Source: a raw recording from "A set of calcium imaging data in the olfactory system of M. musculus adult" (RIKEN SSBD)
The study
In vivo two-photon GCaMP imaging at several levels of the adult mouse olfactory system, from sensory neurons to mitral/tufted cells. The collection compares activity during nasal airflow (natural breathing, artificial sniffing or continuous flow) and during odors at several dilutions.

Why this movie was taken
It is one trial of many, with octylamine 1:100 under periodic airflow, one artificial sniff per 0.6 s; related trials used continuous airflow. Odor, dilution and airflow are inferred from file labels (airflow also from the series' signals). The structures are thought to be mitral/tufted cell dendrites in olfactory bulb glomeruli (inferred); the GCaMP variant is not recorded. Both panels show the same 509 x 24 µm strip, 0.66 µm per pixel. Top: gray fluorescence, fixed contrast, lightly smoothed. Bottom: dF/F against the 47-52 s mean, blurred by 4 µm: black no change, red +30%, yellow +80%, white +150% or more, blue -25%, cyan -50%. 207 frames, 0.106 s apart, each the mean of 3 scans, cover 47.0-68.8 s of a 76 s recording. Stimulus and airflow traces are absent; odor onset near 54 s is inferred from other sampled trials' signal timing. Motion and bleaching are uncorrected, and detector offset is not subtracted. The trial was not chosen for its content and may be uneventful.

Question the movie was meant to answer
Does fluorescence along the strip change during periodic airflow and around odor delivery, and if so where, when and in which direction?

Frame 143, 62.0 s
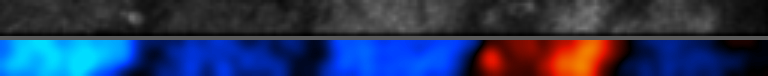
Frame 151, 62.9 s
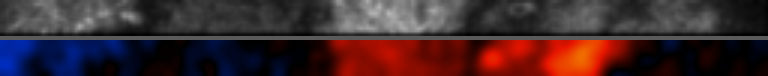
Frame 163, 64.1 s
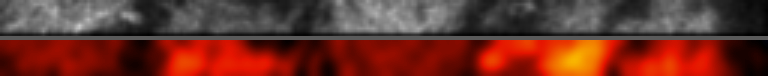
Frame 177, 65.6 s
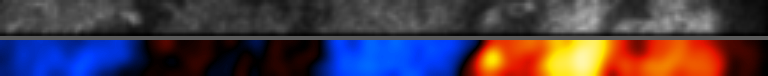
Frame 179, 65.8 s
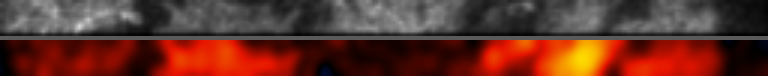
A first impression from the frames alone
A second excitation builds after the probable odor offset and runs nearly opposite in phase to the airflow-driven tufts. Seen: after falling to about +15%, straggler calcium climbs from 62.0 s, through 75-85% near 63.7 s and 110% near 65.6 s, to peaks near 140% by the end. It is high when the first, second and central tufts are low (65.6, 66.2, 67.4 s) and low when they peak (65.8, 67.0, 67.6 s). Passive clearance cannot produce a rise, so calcium must re-enter. Its drops start about 0.1 s before the neighbours jump, so inhibition by their bursts cannot start them. Known: mitral and tufted cells can lock to opposite sniff phases through inhibition. Inferred causes: retained octylamine arriving late in each sniff, persistent tuft firing gated by sniff-timed inhibition, or a mainly mitral tuft. Background notes say continuous-flow trials show a similar build-up without the 0.6 s rhythm, so the excitation and its pacing may have separate causes.

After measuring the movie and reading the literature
After the odor, one glomerulus reverses its rhythm
After octylamine probably ends, the glomerulus that it excited most brightens again over several seconds, and in both of two trials with artificial sniffs it is now brightest when its neighbors are dimmest, although it kept time with them before and during the odor; the cause is untested and lingering odor may be enough.

The cause is untested: there is no sensory-axon signal, odor trace, airflow trace or odor-free trial. What is seen concerns one glomerulus in two periodic trials, with two continuous-airflow trials for comparison.

In this strip of mouse olfactory bulb, artificial sniffs strongly drive the first and central glomeruli, while the glomerulus just beyond the center, the straggler, barely responds. In the periodic trials octylamine excites the straggler more than any other region measured. When the odor probably ends, near 60.5 s, its signal falls to about a third above baseline, then climbs for over six seconds to +181%. Indicator clearance cannot produce that.

The unusual part is timing. Before and during odor the straggler peaks within 30 ms of the central glomerulus; after 63.5 s it peaks 263 ms later in a 0.6 s cycle, 246 ms in the second trial. Cycle by cycle, it is more than a quarter cycle away in 22 of 22 late cycles and 0 of 40 earlier ones. The central glomerulus keeps its clock, so the straggler moved. A small neighboring spot follows, the right-hand glomerulus shifts partway, and the second glomerulus, also odor-driven, does not.

Averaging three scans leaves nearly six frames per sniff, and the reversal is in every part of the straggler. In-plane motion and saturation do not explain it; depth motion was not measured. The excerpt hides how it ends.

With continuous airflow the build-up is a plateau without the sniff rhythm in 2 of 2 trials. Sniffing is therefore not needed for the excitation but is needed for its pacing.

I lean, at about 40%, toward lingering or leaking octylamine diluted by each clean-air pulse. In periodic trials late size follows odor response (rank correlation 0.94), but in continuous trials this weakens to 0.6, and a climb despite flushing is awkward unless recovery from adaptation outpaces odor loss. Nearly as likely is persistent tuft firing interrupted by sniff-timed inhibition. The reader argued that neighbors cannot start the drops. The straggler does fall 54 to 75 ms before the central glomerulus rises, but unseen neurons could still inhibit it. Fixed mitral identity is unlikely, since it was in step earlier.

The nearest study I opened reports long-lasting glomerular activity after odor, but with odor-activated glomeruli suppressed. Another reports mitral spikes advancing about 60 ms during odor. What remains new is the reversal of sniff phase after odor. The likely source paper and the "odor afterimage" paper could not be opened, so this is provisional.

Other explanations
1) Persistent mitral/tufted firing or rebound, cut each sniff by circuit inhibition: about 37%. For: undershoot then recovery in G1, G2 and G5 of periodic trials; opposite phase to airflow-driven glomeruli; no rhythm in continuous flow. Against: S starts to fall 54-75 ms before G3 turns up, which weakens these neighbors as the trigger but does not exclude inhibition from unseen glomeruli or axon-driven interneurons. It also predicts persistence mostly in odor-driven tufts, again only weakly ranked in continuous trials.
2) Unrecorded second odor delivery or airflow change: about 13%. G3's stable phase argues against an airflow change; odor delivery was not recorded.
3) Fixed mitral rather than tufted identity: about 5%. Against: S was in step in 40 of 40 earlier cycles. A change in which cells dominate is untested.
4) Motion, focus, neuropil or processing artefact: about 5%. Sniff-locked shift 0.06 px or less, late drift 0.25 px or less in the periodic trials; sign reversed in 28 of 28 blocks. Depth motion was not measured directly. The dim edge region also rises late by 23-40%, so a little of the slow rise may be scattered light or background.
5) Passive indicator clearance cannot produce the rise.

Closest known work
Nearest opened: PMC13066794 (passages read), odor-specific activity lasting many seconds after odor in mouse bulb glomerular dendrites. Same: long post-odor dendritic activity. Differs: their OFF pattern is inverted relative to ON (ON glomeruli suppressed), here the strongest ON region is re-excited; the passages read do not report sniff phase. Left as new: the reversal of sniff phase after odor, in one glomerulus.
PMC7378796 (passages read): putative mitral spikes advance about 60 ms during odor; not a near-reversal afterwards.
PMC8059884 (passages read): glutamate input can rise slowly or outlast odor and matches tuft suppression; no post-odor phase reversal in the passages read.
PMC3610170 (passages read): offset can give apparent responses when sniff bursts occur; here sniff timing is steady.
PMC5719977 (searched for offset terms): no match except a citation.
Not openable: Patterson 2013 "odor afterimage" (PMC3761593). Matsumoto 2009 "odor-induced persistent discharge" was seen only as a citation.

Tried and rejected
Display saturation, duplicate frames, in-plane sniff-locked motion: none large enough. Spill-over from G3: wrong sign. Changed sniff clock: G1, G2 and G3 keep nearly their baseline phases. Slow-trend removal as the cause: reversal holds with single-cycle fits using only a local line, 22 of 22. Averaging of 3 scans: about 5.7 frames per sniff resolve a half-cycle change, and the same averaging gives no reversal in 40 earlier cycles. Excerpting: the file starts at 47 s and stops at 68.8 of 76 s, so it cannot create the reversal but hides how it ends. Late rhythm in continuous trials: not found by a fit that finds it in periodic trials. Failed calls: 1 and 33 (script errors), 31 (search limit).

